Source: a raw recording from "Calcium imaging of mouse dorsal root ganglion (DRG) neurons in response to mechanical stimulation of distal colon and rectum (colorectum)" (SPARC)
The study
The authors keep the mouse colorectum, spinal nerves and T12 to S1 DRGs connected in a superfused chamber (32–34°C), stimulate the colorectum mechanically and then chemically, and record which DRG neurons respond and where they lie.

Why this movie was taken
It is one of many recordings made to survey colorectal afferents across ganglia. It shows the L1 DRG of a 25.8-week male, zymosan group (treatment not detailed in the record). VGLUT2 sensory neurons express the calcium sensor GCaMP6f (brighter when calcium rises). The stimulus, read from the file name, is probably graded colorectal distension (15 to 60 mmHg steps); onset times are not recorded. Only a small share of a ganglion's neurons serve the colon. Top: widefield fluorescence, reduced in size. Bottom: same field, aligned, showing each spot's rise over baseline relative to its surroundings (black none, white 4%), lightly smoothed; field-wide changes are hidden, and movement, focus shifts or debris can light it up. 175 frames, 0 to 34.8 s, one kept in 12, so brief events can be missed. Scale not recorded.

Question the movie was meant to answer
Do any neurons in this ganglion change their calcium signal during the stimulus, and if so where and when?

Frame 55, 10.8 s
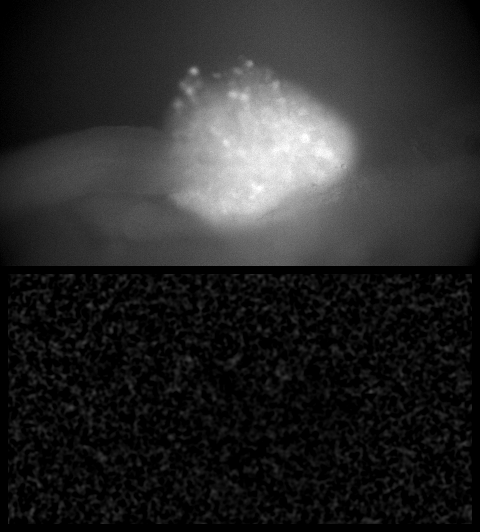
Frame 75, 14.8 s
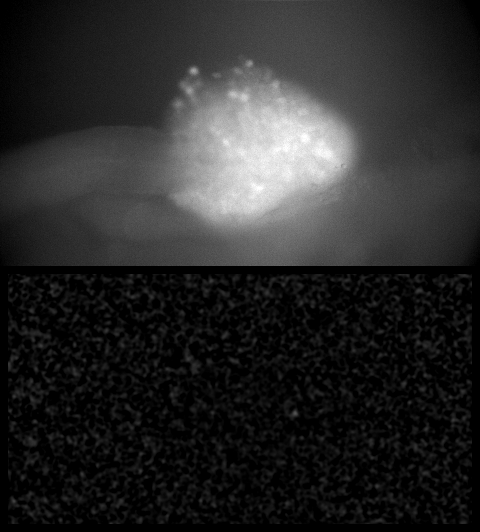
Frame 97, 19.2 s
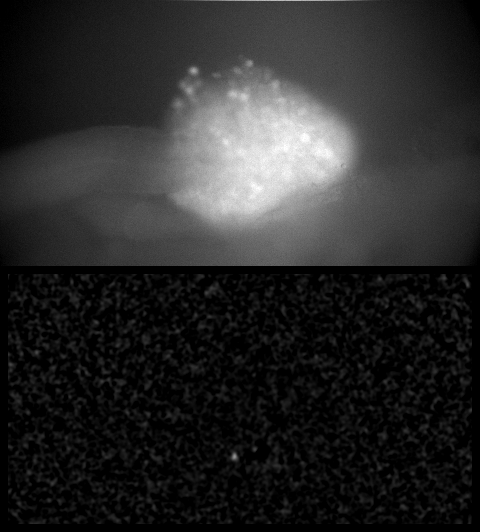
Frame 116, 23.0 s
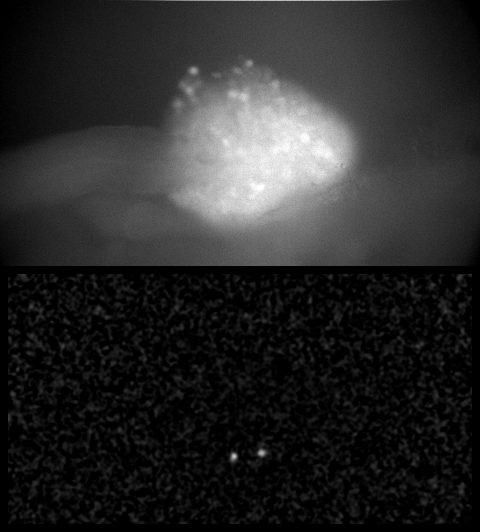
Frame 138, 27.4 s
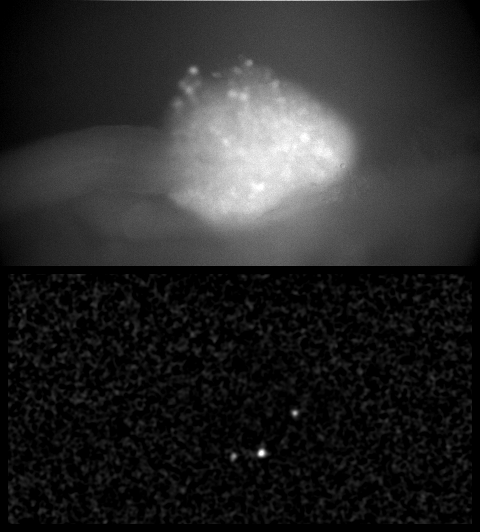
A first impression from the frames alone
One sensory neuron drops well below its own reference for several seconds, then switches to a long plateau. Seen: after small rises at about 12.8, 14.3 and 15.2 s, this soma becomes a soma-sized dark spot (about 6% below reference relative to its surroundings, per the notes), clear at 18.8 to 20.8 s. The same spot turns bright by 21.8 s and stays bright to the end. Known: resting GCaMP6f signal can include calcium from ongoing firing. Inference: the cell was tonically active in the first 15 s, so the reference is inflated. The dip would then be a real pause, and the plateau would be larger than displayed. A neuron whose main event is a drop would be missed by analyses that score only rises. Whether the pause conditions the later discharge is open.

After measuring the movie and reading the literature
A busy sensory neuron pauses, then resumes
One sensory nerve cell that had been glowing with calcium faded to near its quiet level for about three seconds and then brightened again; the timing did not follow the gut stretches in a repeatable way and the same cell wanders up and down in all four recordings of this ganglion, so this looks like ordinary ongoing activity.

The fall is real: one soma, one clear pause in this movie, and one more in the other three movies of the ganglion. Between 15.2 and 18.8 s its raw fluorescence drops about 4% against its surroundings (6% at the most affected pixel), stays low until about 21 s, then recovers within a second. None of 400 random patches dips as deep. Movement is below half a pixel and comes at other times. The bright plateau is clipped in the 8-bit images, but unclipped pixels keep both dip and rise.

What cannot be tested comes first: there is no nerve block, electrode, pressure trace or stimulus-free recording. A calcium fall is seen; a pause in firing, and its being spontaneous, are inferred.

The evidence favours a pause from an active level. In unclipped pixels, the cell's declines head towards the same level in 4 of 4 movies (0.994-0.996), so the trough looks like a quiet level, not an undershoot. The cell is above that level 89, 79, 24 and 49% of the time: it is mainly active in the two distension movies, and mainly quiet with bouts in the two flow movies. Its decay here (about 2-2.6 s) is near the 1-1.9 s of neighbours after positive transients.

Several measurements cut the other way. Declines in other movies are slower (3.6-5 s), suggesting tapering. Two further fits in this movie miss the common level. The trough here is slightly higher than the lowest seen, so silence may be incomplete.

Tissue shifts show identical step times in both distension movies, consistent with published 5-s steps. The cell has no average step response in either run (p 1.00 and 0.62), but its two traces are opposed (r -0.71) beyond a circular-shift null. With so few events that null is weak; it argues against repeatable locking but leaves a run-dependent influence possible. A neighbour rises as this cell falls, but that relation is significantly negative in only 1 of 4 movies and significantly positive in another. Whether the pause shapes later discharge cannot be judged from two pauses.

The nearest work opened, PMC11017743, showed that blocking the nerve of inflamed mice reveals a true baseline under the apparent one. What is left is a natural, seconds-long example in one cell of one zymosan-group mouse. The source passages score rises only, so such falls would probably go unscored. No link to zymosan or to colon afferents in general can be claimed.

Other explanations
1. Distension influences the cell, differently in each run (about 12%). For: A is low in part of the 45 mmHg-like step here and throughout most of the last step in Lyr1_2d; traces opposed, p below 0.01. Against: here the fall starts mid-step, recovery comes mid-step, and the last step has the highest mean (per-step means 1.095, 1.082, 1.128 here; 1.106, 1.102, 1.056 there); on-off p 1.00 and 0.62.
2. Movement, focus or registration (about 1%): onset and offset fall between motion steps, C, D and ring flat, unregistered trace agrees.
3. Drop created by baseline calculation (about 1%): it is in raw counts. The label 'below reference' does depend on an active reference.
4. Saturation: distorts plateau and the early high level in the disc; cannot make the dip, which persists in unclipped pixels.
5. Cross-inhibition from cell B (about 3%): A-B r -0.04 here (p 0.90), -0.75 in Lyr1_2d (p below 0.01), +0.53 (p below 0.01) and +0.58 (p 0.49) in shear. Negative and significant in 1 of 4, positive and significant in 1 of 4. Over 3-20 s of the main movie alone r reaches -0.69 at a 1.6-2 s lag, which favours this rival but was a chosen window.
6. The pause conditions the later discharge (about 3%): 2 pauses only; the longer one was followed by a brief transient, not a plateau. Not testable with n = 2.

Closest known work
Nearest: PMC11017743 (opened, passages): in vivo GCaMP6s, mouse L4 DRG, inflammation; lidocaine on the nerve silenced spontaneous firing and 'revealed the true baseline level of calcium'. Same: an active DRG neuron's reference lies above its silent level. Differs: somatic nerve, drug block. Left as new: only an unprompted, seconds-long example in a gut-connected L1 ganglion, 2 pauses in one cell.
PMC6513768 (opened, passages): same kind of ex vivo preparation; summation raises baseline above 0.5 Hz, recovery in 1-2 s.
PMC7991386 (opened, passages): method; same summation.
PMC10549771 (opened, passages): proprioceptor GABA represses nociceptors in DRG; a possible mechanism for rival 5, untested.
PMC6625980 (abstract only): DRG activity higher in awake than anaesthetised mice.

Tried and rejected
Registration artefact; ring or field dip; random discs (0 of 400); clipping (unclipped rim keeps the dip); display or averaging (the dip is in single raw frames of the top panel). Mean stimulus effect: none in 2 of 2 runs (p 1.00, 0.62). Simple, repeatable locking: rejected, though opposed traces leave run-dependent effects open. A-B antagonism: inconsistent over four movies. Undershoot below quiet level: no evidence, 4 of 4 rim asymptotes agree. Not relied on: fit 2.2-6.6 s (unstable), fit 8.4-11 s (short), saline dip search (shared time courses).
Processing: the bottom panel clips falls to black and is smoothed, so its dark spot alone proves nothing; the raw panel was used. One frame in 12 is kept, so brief firing during the low period could be missed, but a 3 s fall cannot come from this sampling. Widefield projection means light from cells above or below could mix in; the soma-sized, single footprint argues for one main source but cannot exclude overlap with the static bright neighbour.

